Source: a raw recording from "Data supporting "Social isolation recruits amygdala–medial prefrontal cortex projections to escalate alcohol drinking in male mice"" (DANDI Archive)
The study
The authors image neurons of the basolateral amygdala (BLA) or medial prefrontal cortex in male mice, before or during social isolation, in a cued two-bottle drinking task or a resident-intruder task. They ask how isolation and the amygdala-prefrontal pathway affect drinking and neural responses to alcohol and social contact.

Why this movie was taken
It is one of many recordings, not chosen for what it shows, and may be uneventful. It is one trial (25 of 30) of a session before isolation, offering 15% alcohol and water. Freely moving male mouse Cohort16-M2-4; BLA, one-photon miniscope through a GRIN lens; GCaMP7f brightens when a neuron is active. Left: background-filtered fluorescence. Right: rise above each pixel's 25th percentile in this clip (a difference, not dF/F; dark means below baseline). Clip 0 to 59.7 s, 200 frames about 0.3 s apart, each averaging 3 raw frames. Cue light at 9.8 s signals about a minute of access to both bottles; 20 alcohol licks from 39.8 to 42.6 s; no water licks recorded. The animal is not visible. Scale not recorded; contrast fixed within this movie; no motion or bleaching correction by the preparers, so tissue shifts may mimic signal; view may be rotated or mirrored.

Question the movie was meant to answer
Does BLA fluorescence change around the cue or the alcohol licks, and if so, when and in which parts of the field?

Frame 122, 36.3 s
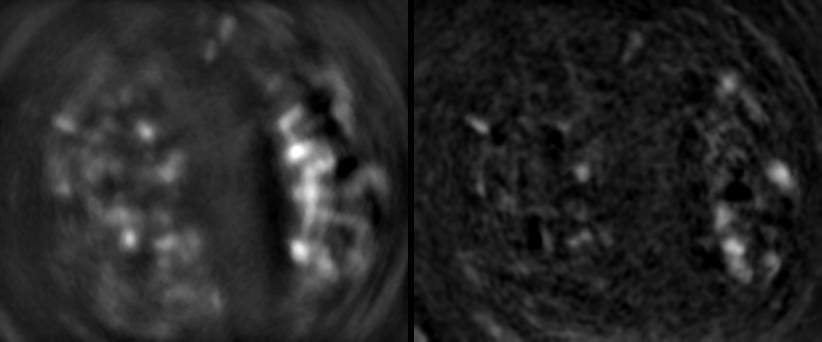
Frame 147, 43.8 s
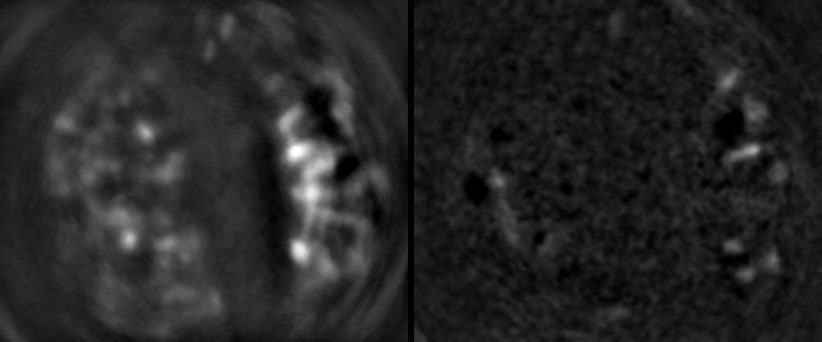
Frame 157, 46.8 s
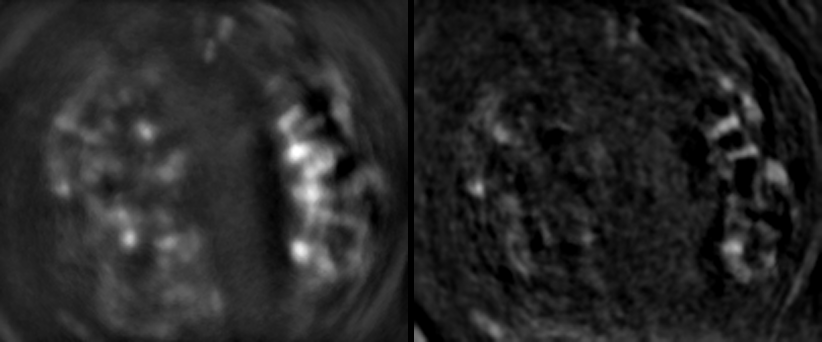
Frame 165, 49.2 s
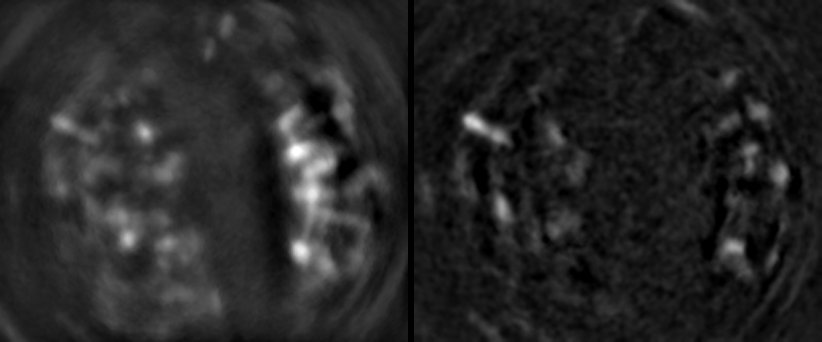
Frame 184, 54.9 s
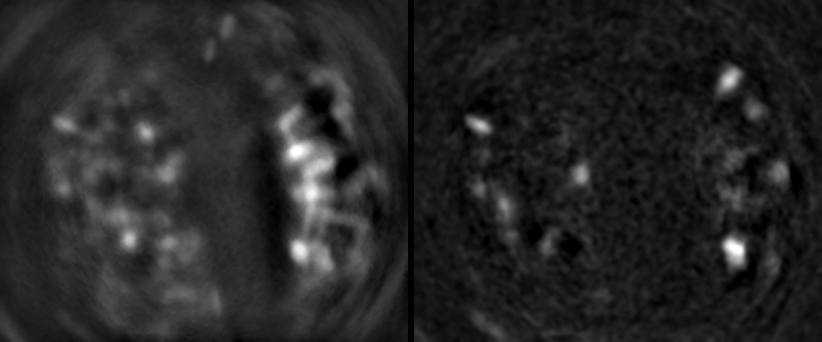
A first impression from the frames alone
Candidate lick-period suppression and rebound at two distant sites. Seen: by 42.6 s, around the last lick, sites in both groups lie well below their own baseline: the upper far-group bar site and small patches in the left group. The left outer-margin patch is deep by 43.8 s. Both main sites then reverse, the left from about 44.7 s and the far one from 45.6 s, becoming clear sources. The earlier notes looked mainly for rises, so opposite-going cells could cancel in the field mean. Inference: licking, or being at the spout, may pause some tonically active neurons, which then fire again once it ends. Caveats: about a quarter of each pixel's samples fall below a 25th-percentile baseline by construction, these are only two sites in one bout, and head position at the spout could shift the tissue.

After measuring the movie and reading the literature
Two amygdala cells fall quiet around drinking
In one alcohol-licking bout, 2 of about 40 imaged amygdala sources dimmed to their lowest level of the minute and then brightened as usual, but the low point came over a second after the last lick, the two rise and fall together at other times too, and 7 bouts in 4 other mice gave no convincing repeat.

What could not be tested comes first: whether these two cells dip on other bouts. Only one of this mouse's 30 trials is available, and the animal is not visible, so drinking and spout position cannot be separated.

The core observation survives measurement for 2 of 39-40 slow-varying regions, in one bout. In the unclipped left panel, the left outer-margin source and the upper far-group source reach their lowest values of this 60 s excerpt at 43.8 and 44.4 s (69.6 and 41.5, against 25th percentiles of 78.5 and 47.5), then climb to 91.4 and 60.9 by 46.8 s. The field moves by less than 0.4 enlarged pixel and registration leaves the dips unchanged. Each dip is the inverted shape of that source's own earlier transient. The smaller patches fail: one cell was already low at 35.4 s, before any lick, and the other varies by a unit or two.

Both sources fire transients all minute. Their longest gaps, 12.0 and 13.2 s, are what random timing gives; their rebound peaks equal earlier peaks, and steeper falls are common. The minimum comes 1.2-1.8 s after the last lick. A new check shows the two sources co-vary even outside the bout (r 0.42; 0.58 overall). A shared low therefore need not involve drinking, and the two dips are not two independent pieces of evidence. Band-pass surround from brightening neighbours adds about 1 unit on the left and perhaps 1-3 on the far side, enough to remove the far dip's claim to be uniquely deep.

Evidence against this ordinary reading: the minima are only 0.6 s apart, both fall in the lick-to-2-s window (0.006 if independent, which they are not), and their correlation rises to 0.88 there. A post-hoc dip-then-rebound count is 6 vs about 1.5 at 39.9 s and stays raised to 41.4 s. It is not raised at 39.6 s, falls to 2 vs 0.55 (p about 0.1) with large-signal regions, and includes noisy traces. Other population measures are near chance: regions going down 10 vs 7.2 (p 0.17), clip minima 4 of 40 vs 3.2. A tissue disturbance at 46.5-48 s overlaps the rebounds.

Seven bouts in four other mice show no convincing repeat, but five had four licks or fewer.

PMC13633117 keeps negative transients and clusters BLA alcohol responses, but the passages read describe no BLA pause or post-bout rebound. Inhibition around consumption events is known in central amygdala. What remains is one suggestive example; its cause is untested.

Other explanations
1. Pause related to drinking or to being at the spout, in a few BLA cells (about 0.22). For: timing, own-footprint negative signal, near-synchronous minima, post-hoc count. Against: one bout; minima 1.2-1.8 s after the last lick; ordinary gap lengths; s1 low before licking; regions going down in the lick window 10 vs 7.2 (p 0.17); clip minima between 39.8 and 44.6 s in 4 of 40 regions vs 3.2 expected; no convincing repeat. Not tested: same cells in other trials; licking versus spout position (animal not visible).

2. Negative surround of neighbours that switch on (contributor; about 0.1 as main cause). A neighbour about 25 px away rises 14.6 units from about 39.9 s and a bar beside the far site rises about 10 at 43 s. Against: estimated surround is too small for the left dip, and that neighbour is already fading at the left minimum. For the far site it is a serious rival.

3. Tissue shift or focus change (about 0.03 for the dips). Against: tiny in-plane shifts and unchanged registered traces. The 46.5-48 s disturbance could distort rebound height. Axial focus was not measured directly.

4. Baseline and display: a 25th-percentile baseline with a -2.1 clip makes shallow lows look black and accounts for the small spots, not for clip minima in the unclipped panel.

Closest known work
Nearest: PMC13633117 (opened in part). Same data and task; averaged BLA alcohol-response clusters from traces that keep decreases. What is left as new: only a single-trial description of two sources dimming and recovering around one bout, not shown to be caused by drinking.

Others opened in part:
- PMC10984017: preprint of the same.
- PMC11033178: central, not basolateral, amygdala of rats drinking alcohol or sucrose; units excited or inhibited around port entry and task events, lick modulation. Differs in nucleus, species and method.
- PMC10942609: BLA units suppressed on cholinergic photostimulation, more so in reinforced sessions. Here there is no stimulation.
- PMC7529459: BLA CaMKII photometry rises with reward retrieval, dips modestly after incorrect pokes. Bulk signal, opposite sign for reward.
- PMC9638002: rat BLA units during social contact, toy or food; selective responses and after-effects, no lick alignment in the passages read.

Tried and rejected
- Motion as cause of the dips: rejected by registration. Registration of the left group alone ranged over 2.5 px, probably because its cells flicker, but gave the same traces.
- Exponential fits of the decline: unstable (tau 1.6 s to effectively linear), so neither passive nor active decay is shown.
- Population lows: 0.119 of ROI samples below own 10th percentile at 39.6-44.1 s vs 0.100 expected, p 0.21. A cluster of ROI minima at 45-48 s coincides with the tissue disturbance and is not taken as biology.
- Event-onset histogram: no drop during licks.
- The dip-rebound count: positive at several window starts from about 39.9 s, but not at 39.6 s or earlier and not with large-signal regions only; the maximum of 6 only equals the 95th percentile of the null maximum over windows. The region list behind checks does not count the left site among its 39.9 s hits, so those two counts are not support for this pair; a check's list does contain both.
- Treating the two sites as independent: rejected, they co-vary throughout.
- Averaging and excerpting: each frame averages 3 raw frames (0.3 s), far shorter than the multi-second dips, so averaging did not create them. The spatial band-pass filter can deepen them. 'Lowest of the clip' refers to this 60 s excerpt only, not the session. One-photon imaging also projects out-of-focus light, so single-cell identity is unproven.

